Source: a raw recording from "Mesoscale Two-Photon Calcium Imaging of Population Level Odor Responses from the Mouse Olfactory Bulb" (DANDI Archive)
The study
Awake, head-fixed Thy1-GCaMP6f mice with a chronic window over the olfactory bulbs get odours from an olfactometer on a running wheel. The authors ask how odours are represented across glomeruli, during an odour and after it ends.

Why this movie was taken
It is one stretch of a long session in which eleven odorants and mineral oil were given for 1 s every 20 s in pseudorandom order; it was not chosen for its content. Male mouse; one plane of the glomerular layer, dorsal surface of both bulbs. GCaMP6f brightens as calcium rises. Top: fluorescence. Bottom: change from the mean before the first odour (dark grey none, white rise, black fall; -18% to +59%), smoothed, dim areas damped. Three strips are stitched; black margins were not scanned. 5 µm per pixel; 142 frames, about 0.42 s apart (6 raw frames averaged), 0 to 59.56 s. Allyl sulfide 5.8-6.8 s; mineral oil (solvent control) 25.8-26.8 s; 1,4-cineole 45.8-46.8 s. Wheel speed is 0.0 except 0.2 at 6-9 s. No motion or bleaching correction.

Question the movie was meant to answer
Does fluorescence change around each odour or solvent pulse and, if so, where, when and for how long?

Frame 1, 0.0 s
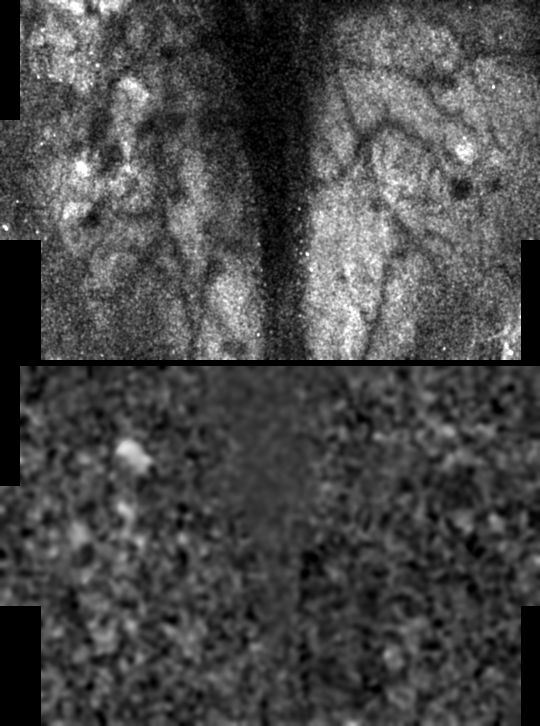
The dorsal olfactory bulbs of an awake mouse are in view, two fields of glomeruli flanking the dark midline, with blood vessels probably forming the dark branching lines and spots. In each glomerulus, axons of sensory neurons that typically express one odorant receptor converge on the apical tufts of mitral and tufted cells, where local interneurons shape the exchange. In Thy1-GCaMP6f mice the sensor sits mainly in mitral and tufted cells, so the signal chiefly reports bulb output neurons, pooled with surrounding neuropil, rather than the sensory axons. Each odour should recruit its own set of glomeruli by exciting some and perhaps suppressing others; mineral oil tests for responses to airflow or solvent.

No odour is being delivered yet, and most of both bulbs sits near baseline with only grainy noise. One glomerulus-sized patch in one bulb, however, is clearly above its own pre-odour mean, with weaker spots just behind it along the same bright strip. Its mitral and tufted cells are therefore probably active already. This could be spontaneous or sniff-driven firing, or a lingering response to the previous trial, about 14 s earlier; a single frame cannot separate these. Since this frame falls within the baseline, the patch should spend part of the next seconds dimmer.

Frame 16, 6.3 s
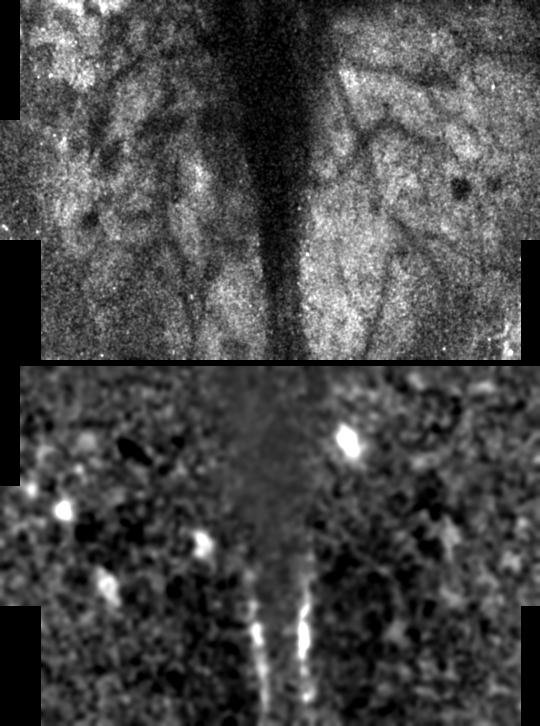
Allyl sulfide is reaching the nose, and a small set of glomeruli has probably begun to respond. Activity stayed near baseline through 5.1 s. Now, about half a second into the pulse, three compact patches and a fainter one are bright in one bulb, with one strong patch near the medial edge of the other, already about 110% above rest. Sensory axons there are probably driving mitral and tufted cells, raising calcium in their tufts, while most glomeruli stay quiet.

The paired streaks along the midline are not activity: both bulbs' edges have closed in on the gap by roughly 30 µm while vessels and glomeruli keep their place in the plane, which suggests an axial brain shift as the mouse stirs on the wheel. That shift could also cause some of the diffuse darkening, so inhibition cannot be read from it.

The early active patch had faded by 0.8 s, favouring a brief spontaneous event over a slowly decaying earlier odour response. It is now about a fifth below rest. Its brief early activity raised its baseline too little to explain that, so either early inhibition or the tissue shift could be responsible.

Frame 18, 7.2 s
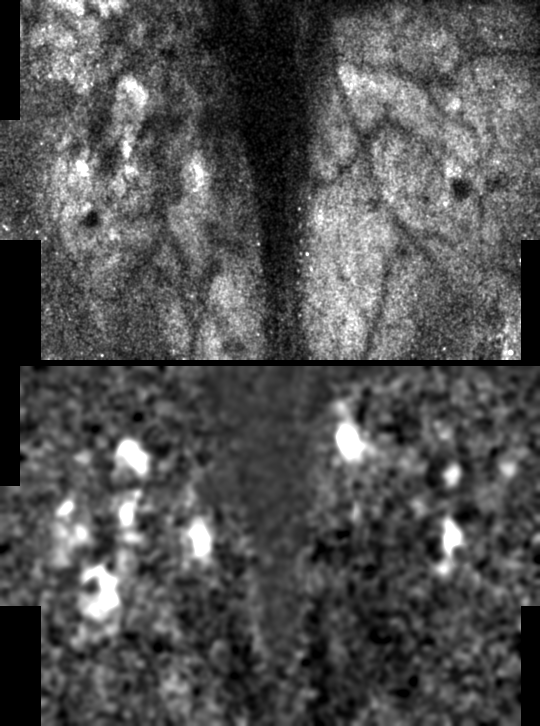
Allyl sulfide is recruiting glomeruli in stages, and the response is still growing about 0.4 s after the valve closed. The first responders stay mostly bright, although one lateral patch is already fading; a lateral glomerulus in the opposite bulb joins by 6.8 s, then several more by 7.2 s. The latest include a large anterior patch with spots behind it, and activity wrapped around a dark, probably vascular spot that contains no sensor. Mitral and tufted cells of the later glomeruli may receive weaker or later receptor input, or more early inhibition; odour lingering in the nose could prolong the drive. Frames this slow cannot assign each step to a sniff.

The large anterior patch is the one active at the start and dark at 6.3 s, and its strip now jumps as a unit, from under 10% at 6.8 s to about 73%. The same output neurons were active together without odour, so this step could be a burst of their own overlapping the response rather than late recruitment.

The midline streaks vanished by 6.8 s while the patches persisted, supporting brief brain movement for the former and calcium rises for the latter.

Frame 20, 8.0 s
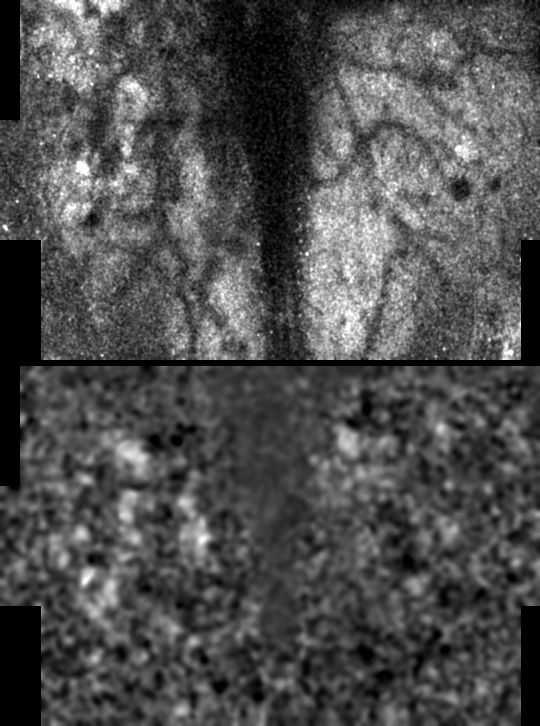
The allyl sulfide response is now shutting down. Output-neuron calcium averaged over the responding glomeruli falls to about a third of its 7.2 s peak by 8.0 s, 1.2 s after the valve closed, having taken some 1.3 s to build up. The order differs between sites. By 7.6 s the smaller lateral spots in one bulb are almost gone, one of them dropping from 52% to 7% within a single frame, and the late recruits in the opposite bulb have more than halved in two cases out of three. The medial early responder in each bulb stays strong until then, fading to 30-40% of its peak by 8.0 s. The anterior patch and the chain behind it are the slowest, still at about half their peak.

Because GCaMP6f can follow so steep a fall, firing at the quickest sites probably stopped soon after 7.2 s, while the strip probably kept firing at a reduced rate. Odour clearing from the nose, receptor adaptation and interneuron inhibition of terminals and tufts could all contribute. No responding glomerulus clearly drops below baseline.

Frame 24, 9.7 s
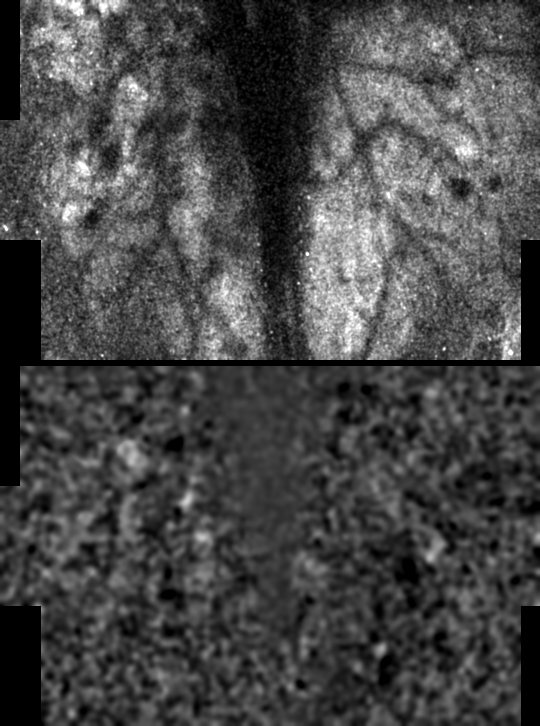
The bulb's output neurons are returning to baseline about 3 s after allyl sulfide's valve closed, but not all together. The large anterior patch holds at about 45% from 8.0 to 8.9 s, then slips to roughly 30% now, with the chain behind it near 20%. A smaller lateral spot in the same bulb follows a similar course, while the opposite bulb's medial responder dwindles to noise by about 9.3 s.

A plateau through 8.9 s is too long for GCaMP6f decay alone, since other glomeruli lost nearly all their signal within one frame, so the strip's output neurons probably kept firing. Residual odour, sniff-driven input or slow local excitation could sustain them; because this patch was also active before the odour, renewed spontaneous activity is equally plausible.

No responding glomerulus shows a convincing undershoot. The small dark spot beside a vessel in the opposite bulb could reflect slight tissue displacement, so it is weak evidence for inhibition.

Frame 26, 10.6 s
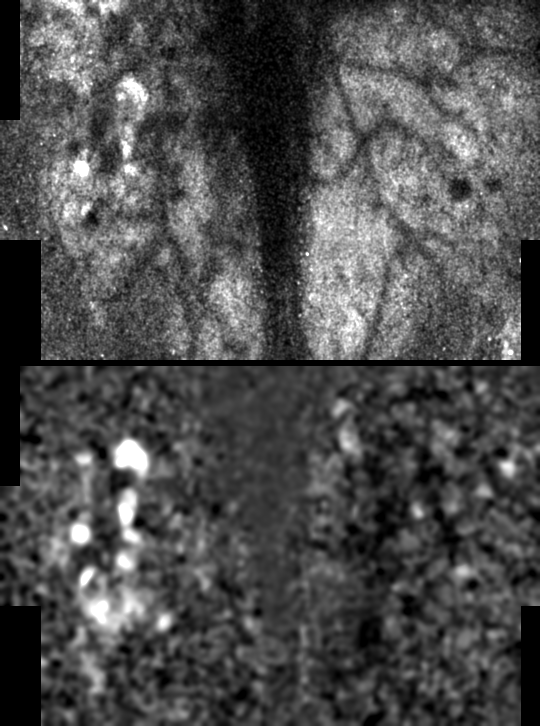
A group of neighbouring glomeruli in one bulb has burst into activity with no odour being delivered, 3.8 s after allyl sulfide's valve closed. The strip had sunk to about 15% and the rest of both bulbs to near baseline at 10.1 s; by 10.6 s the large anterior patch, the chain behind it and a lateral and posterior group are strongly bright, the strip at about 73%. The opposite bulb takes a small part: one lateral glomerulus rises by nearly half, and its medial allyl sulfide responder by about 40%, roughly a quarter of its odour response. The same sites brighten in the raw fluorescence while vessels stay in place, so this is probably calcium rather than movement.

Because glomeruli in both bulbs rise within one frame, a shared input is likelier than tufts igniting on one side alone. Bulb output follows breathing even without odour (PMC3610170), so a sniff, perhaps carrying residual odour, fits the re-lit responder; central feedback is another possibility, and neither is recorded here.

The strip also rose as a unit at 7.2 s, so that step may have been a similar burst overlapping the response.

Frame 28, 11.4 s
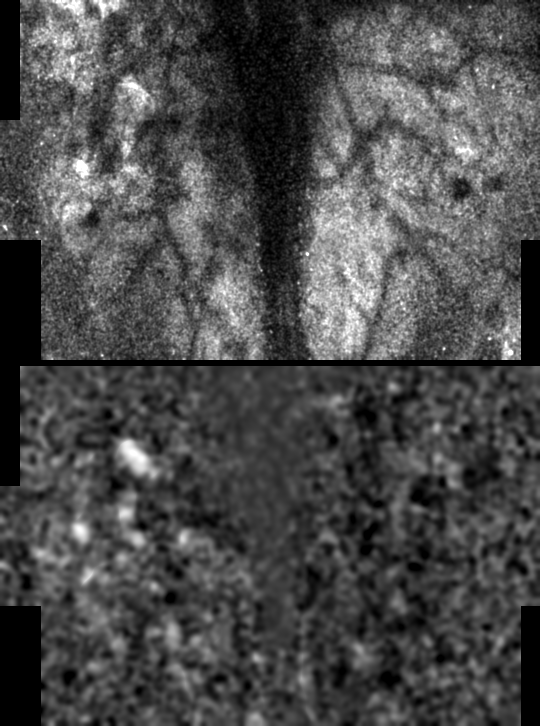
The burst is collapsing, and its glomeruli leave it at different rates although they brightened within the same frame. By 11.0 s the posterior group has halved, and at 11.4 s it is below a fifth of its peak. The anterior patch, the chain and the lateral spot fall more slowly and still hold roughly 55-75% of their burst level. In the opposite bulb the medial site is back to baseline and the lateral glomerulus is fading to about a third of its peak.

The posterior group's fall approaches GCaMP6f's own decay, so its output neurons probably stopped firing soon after 10.6 s, perhaps as input ended or interneurons inhibited their tufts. The strip probably keeps firing, although a larger initial calcium load would also take longer to clear. It outlasted other sites at 8.9 s too, suggesting that persistence belongs to these glomeruli rather than to the odour. The anterior patch's more elongated shape may reflect uneven activity among tufts, but a slight plane shift could also produce it.

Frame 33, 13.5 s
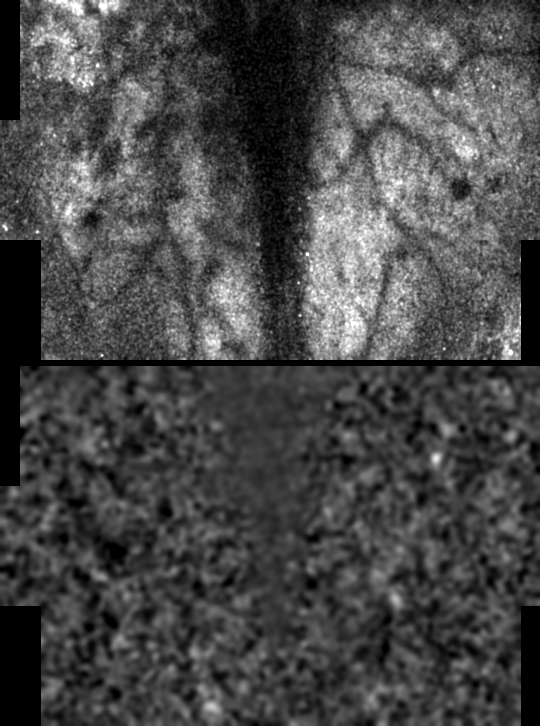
The last of the burst has ended, and both bulbs are back near baseline about 6.7 s after allyl sulfide's valve closed. The lateral spot is down to about half its burst level by 11.8 s; the anterior patch and the chain behind it stay raised, weaken by 12.2 s, remain visible at 12.7 s and are gone by 13.1 s, as is the lateral spot. The opposite bulb's lateral glomerulus returns to baseline by 12.2 s. Persistence is therefore shared along this strip rather than peculiar to the anterior glomerulus, as I suggested.

A signal still present some 2 s after the burst outlasts what GCaMP6f decay alone would usually leave, so these output neurons probably kept firing at a falling rate. In bulb slices tufted cells of a glomerulus excite inhibitory neighbours strongly but not each other (PMC8664379), so continuing outside input or slow synaptic currents may explain this better than mutual excitation. No clear undershoot follows.

A posterior spot at 11.8 s and the small spots now in the opposite bulb are too brief to count as glomerular responses.

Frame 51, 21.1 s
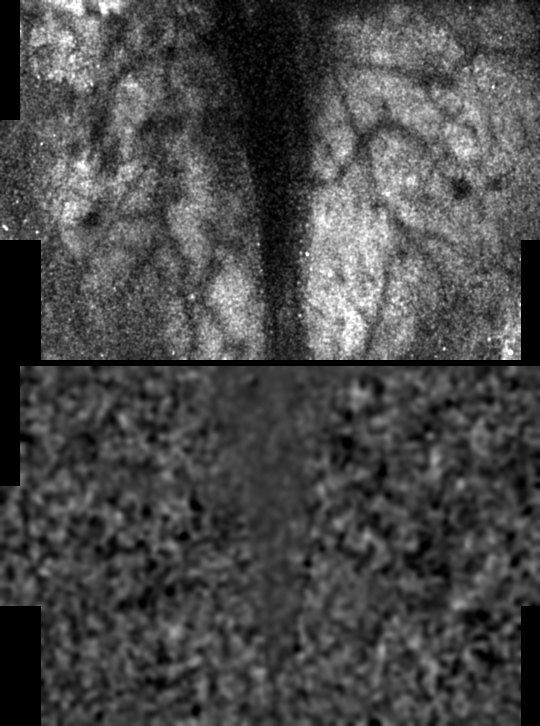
The bulb's output neurons have settled into a quiet resting state, and both bulbs remain near their pre-odour level about 14 s after allyl sulfide's valve closed. The strip that carried the burst shows one faint flicker, about 15% at 13.9 to 14.4 s, then stays quiet. Mitral and tufted cells may still fire with each sniff, but probably too weakly or asynchronously to lift pooled calcium above noise, with local inhibition helping to keep tufts below burst threshold.

The opposite bulb shows only faint, short-lived changes. A small lateral patch at 17.3 s could be weak spontaneous activity, but the accompanying posterior haze includes streaks along vessels, suggesting slight tissue displacement. The spot at that bulb's medial edge at 18.6 s is equally ambiguous.

No lasting excitation or suppression is evident, so nothing obvious from allyl sulfide is carrying over toward the solvent trial.

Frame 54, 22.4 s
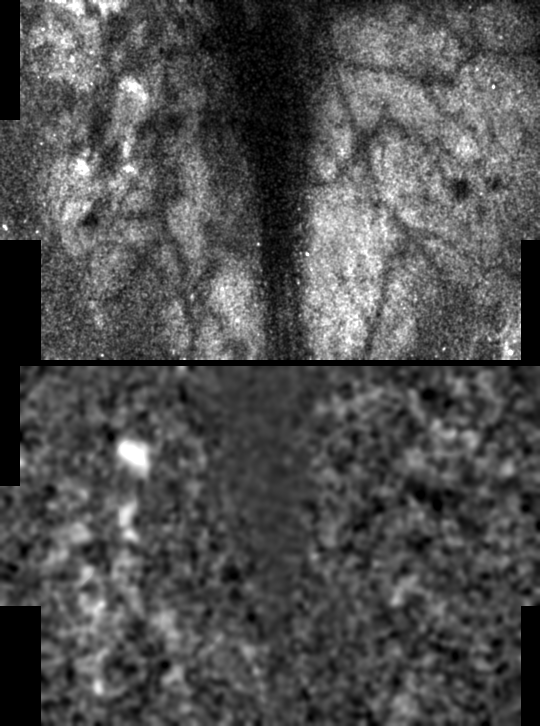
The glomerular strip that burst at 10.6 s is firing again, with no odour or solvent being delivered: this is 15.6 s after allyl sulfide's valve closed and 3.4 s before mineral oil. Its output neurons were at baseline through 22.0 s. By 22.4 s the anterior patch is strongly bright and the chain behind it clearly raised, in the raw fluorescence too, while vessels stay in place. The same lateral glomerulus of the opposite bulb rises again, by about 28%, but the medial allyl sulfide responder does not.

A return after so long a quiet spell makes leftover odour unlikely and supports an odour-independent event, with the same anterior patch and weaker spots behind it also active at 0.0 s. A fixed group that includes both bulbs points to a recurring shared input, such as a sniff, a trace of background odour or feedback from the brain, none of which is recorded here; easily excited tufts may amplify it.

The lateral and posterior group joins at roughly half to two thirds of its 10.6 s level, so the burst is either smaller this time or still spreading. Any activity here during the solvent pulse must be judged against this background.

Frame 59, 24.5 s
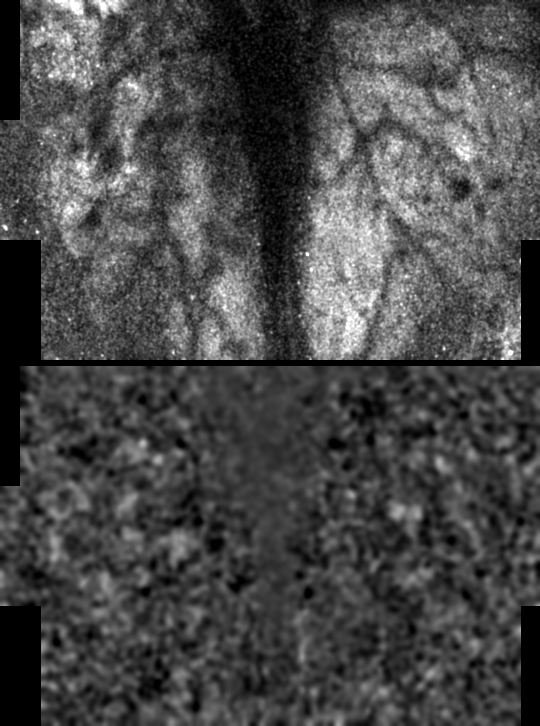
The spontaneous burst has run its course in about 2 s, leaving the strip near baseline 1.3 s before mineral oil. The anterior patch and the chain behind it peak by 22.8 s, when the posterior group reaches about 40% and the opposite bulb's lateral glomerulus 38%. The opposite glomerulus and the posterior group fade first. The anterior patch and the chain decline together: at 24.1 s they still hold about half and two thirds of their peaks, and only now are they close to noise.

This resolves my earlier uncertainty: the burst spread slightly further but stayed smaller than at 10.6 s. The strip's similar duration despite weaker neighbours suggests that its persistence depends on its own local circuit or on a shared input, rather than on recruiting the wider group. Firing probably continued past the peak, since the strip stays bright too long for GCaMP6f decay alone.

The opposite bulb's medial field dims by about 7% during the burst, as it did at 10.6 s. This is the field that darkened with the 6.3 s brain shift, so a slight movement, perhaps from a sniff, may accompany each burst; weak inhibition cannot be excluded.

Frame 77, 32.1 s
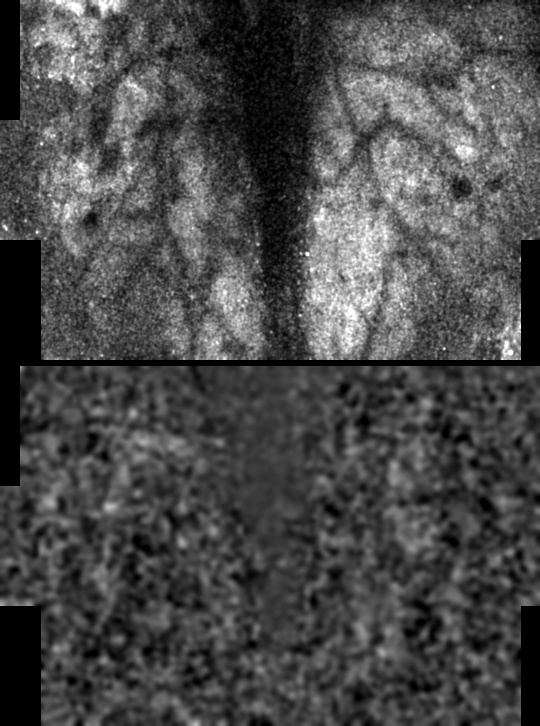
The bulb's output neurons show no clear response to mineral oil. From 26.2 to 27.5 s, spanning the delays at which allyl sulfide rose and peaked, neither the medial responders nor the lateral glomeruli rise above noise, and no glomerulus-sized area changes beyond its ordinary resting range. Airflow or solvent alone therefore probably cannot explain the allyl sulfide response.

Two small exceptions are weak. A spot beside a vessel branch in the opposite bulb brightens for one frame at 26.2 s, but the same place flickered near 17 and 20 s without a stimulus. A tiny bright spot in the bursting bulb at 27.0 s is smaller than a glomerulus and does not last.

The anterior strip that bursts spontaneously also stays quiet, so the pulse evidently did not ignite it; reduced excitability after its recent burst could contribute.

The opposite bulb brightens faintly and diffusely at 29.6 and 30.8 s, easing by 32.1 s. This haze begins nearly 3 s after the valve closed and has no stable glomerular outline, so a slight plane shift or weak neuropil activity is likelier than a solvent response. No lasting suppression appears.

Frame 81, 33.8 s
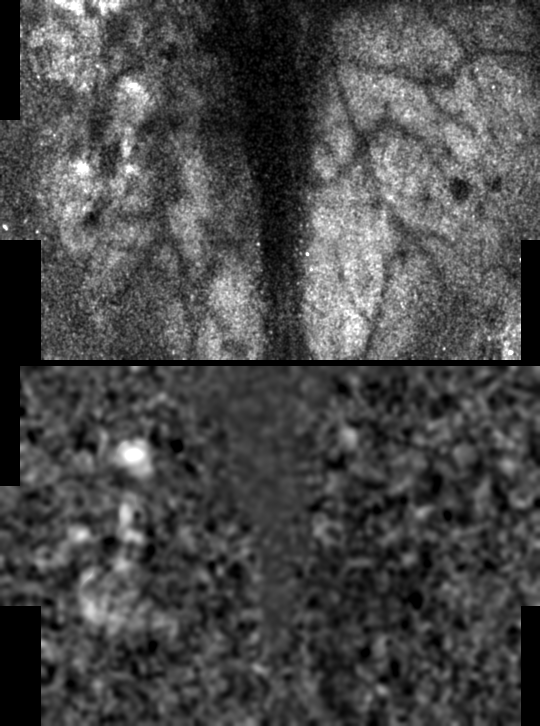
The same strip has burst a third time with no odour present, 7 s after mineral oil's valve closed, which favours a self-recurring event over a solvent effect. At 33.8 s output neurons in the anterior patch are strongly bright and the chain behind it clearly raised. A lateral spot and a broad posterior group join too, about as strongly as at the 22.4 s onset. The opposite bulb's lateral glomerulus rises by about 27%, and its medial allyl sulfide responder by a similar, barely significant amount, so the event again reaches both bulbs though it is far stronger in one. The brightest sites also rise in raw fluorescence.

The strip probably leads: the anterior patch climbs to 20-28% at 32.9 and 33.4 s, with the chain and lateral spot near 20% by 33.4 s. A slowly growing input could recruit the most sensitive glomeruli first, or their tufts could be approaching threshold on their own.

The clear burst onsets fall 11 to 12 s apart, suggesting slow recovery or a slow input. Two intervals cannot establish a rhythm, and if the strip's 7.2 s rise was also a burst, one interval was only 3.4 s, which argues against a fixed recovery time.

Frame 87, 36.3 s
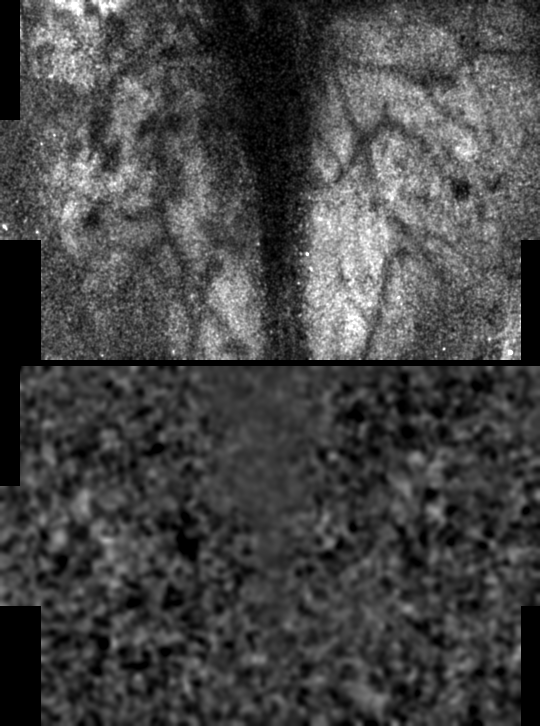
The third burst has ended the way the earlier ones did, with the wider group dropping out first and the strip last, leaving both bulbs near baseline by 36.3 s. The anterior patch, chain and posterior group all peak together at 34.2 s, when the lateral spot is still up. By 34.6 s the posterior group is down to about a third. The anterior patch and front of the chain stay bright, dim to about half at 35.1 and 35.5 s, and are lost at 35.9 s. The opposite bulb's lateral glomerulus fades from 33.8 s, and a small spot anterior to it is raised from 34.2 to 35.1 s, so that bulb takes a minor part.

A common peak gives no sign of spread from the anterior glomerulus; a shared input fits better. All three bursts kept the strip active for roughly 2 s despite differing breadth, so termination could lie in that input, in interneuron inhibition within the strip, or in both. No clear undershoot follows in the strip. The opposite bulb's medial field again dims, by about 9% at 34.2 s, which could be slight brain movement or weak inhibition.

If the 11 to 12 s spacing holds, another burst could fall around 45 s and contaminate the 1,4-cineole trial.

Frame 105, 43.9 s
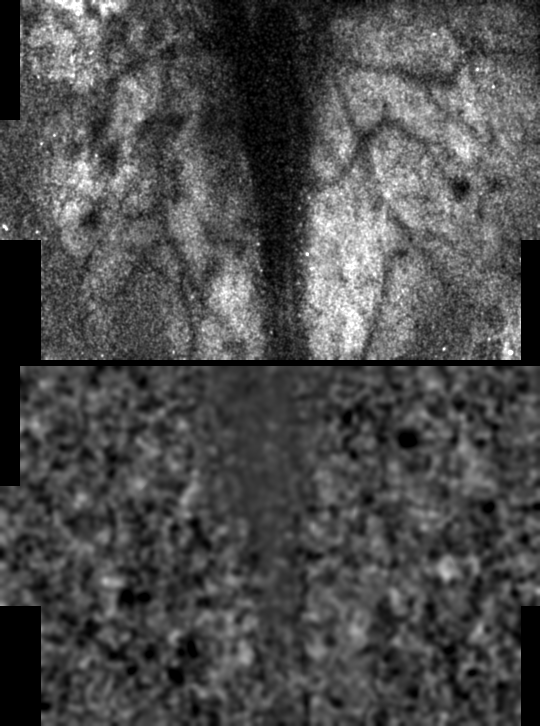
The bulb's output neurons have mostly returned to their quiet state, and both bulbs are near baseline 1.9 s before 1,4-cineole. The bursting strip is not silent throughout, however. At 37.2 s, only 1.3 s after the third burst ended, the anterior patch, the chain and the lateral spot rise together to about 25-35%, with about 20% in the opposite bulb's lateral glomerulus, while the posterior group stays at baseline. Most of this is gone within one frame. The full group is therefore not needed, and the strip can be re-activated almost at once, which argues against a long refractory period after each burst. A single effective sniff is one possible cause.

No rise follows from 38.9 to 43.9 s. A small lateral patch beside a vessel at 37.6 s is gone by 38.9 s, so it could be weak local firing or noise. The diffuse brightening of one bulb at 41.4 s comes with a thin streak along its medial edge, suggesting slight tissue displacement more than coordinated glomerular activity. It has mostly eased by 42.7 s, and the faint mottling now has no stable glomerular outline. No lasting suppression is evident, leaving a fairly clean starting point for the odour unless a burst intervenes.

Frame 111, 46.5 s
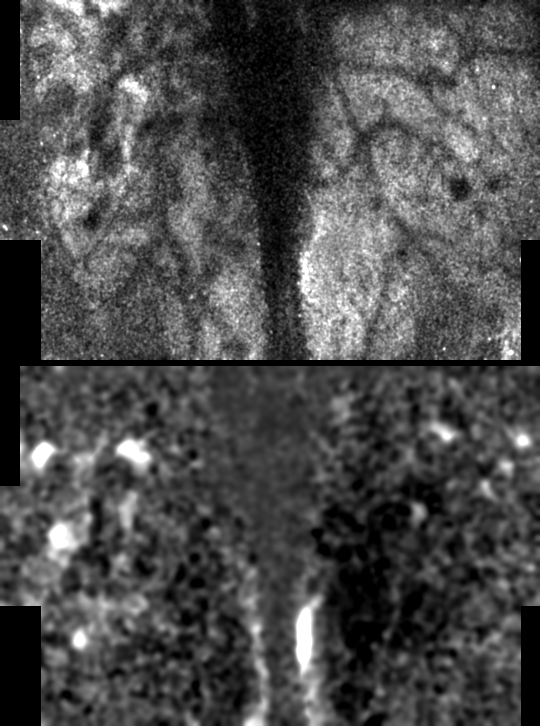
1,4-cineole is recruiting output neurons in both bulbs about 0.7 s into its pulse. A far lateral anterior patch in the bulb that bursts was already faintly up at 46.0 s and now stands about 150% above rest; a lateral and a small rear patch there rise by 75-120%. In the opposite bulb a small far lateral glomerulus rises by about 84%. That glomerulus and the far lateral patch answered neither allyl sulfide nor mineral oil and took no clear part in the bursts, so receptor-driven input from this odour is the likeliest cause.

A fourth burst is probably mixed in: the anterior patch and the chain behind it rise together, 12.7 s after the last large onset, and so do the two opposite-bulb sites that accompanied earlier bursts. The odour itself, or the sniff that drew it in, could have triggered them.

The brain also shifts, as at 6.3 s: a streak at one bulb's medial edge at 46.0 s becomes paired midline streaks now, although the wheel is still. A sniff or startle to the odour could cause this. The opposite bulb's broad medial darkening probably reflects this shift, so it is not evidence of inhibition.

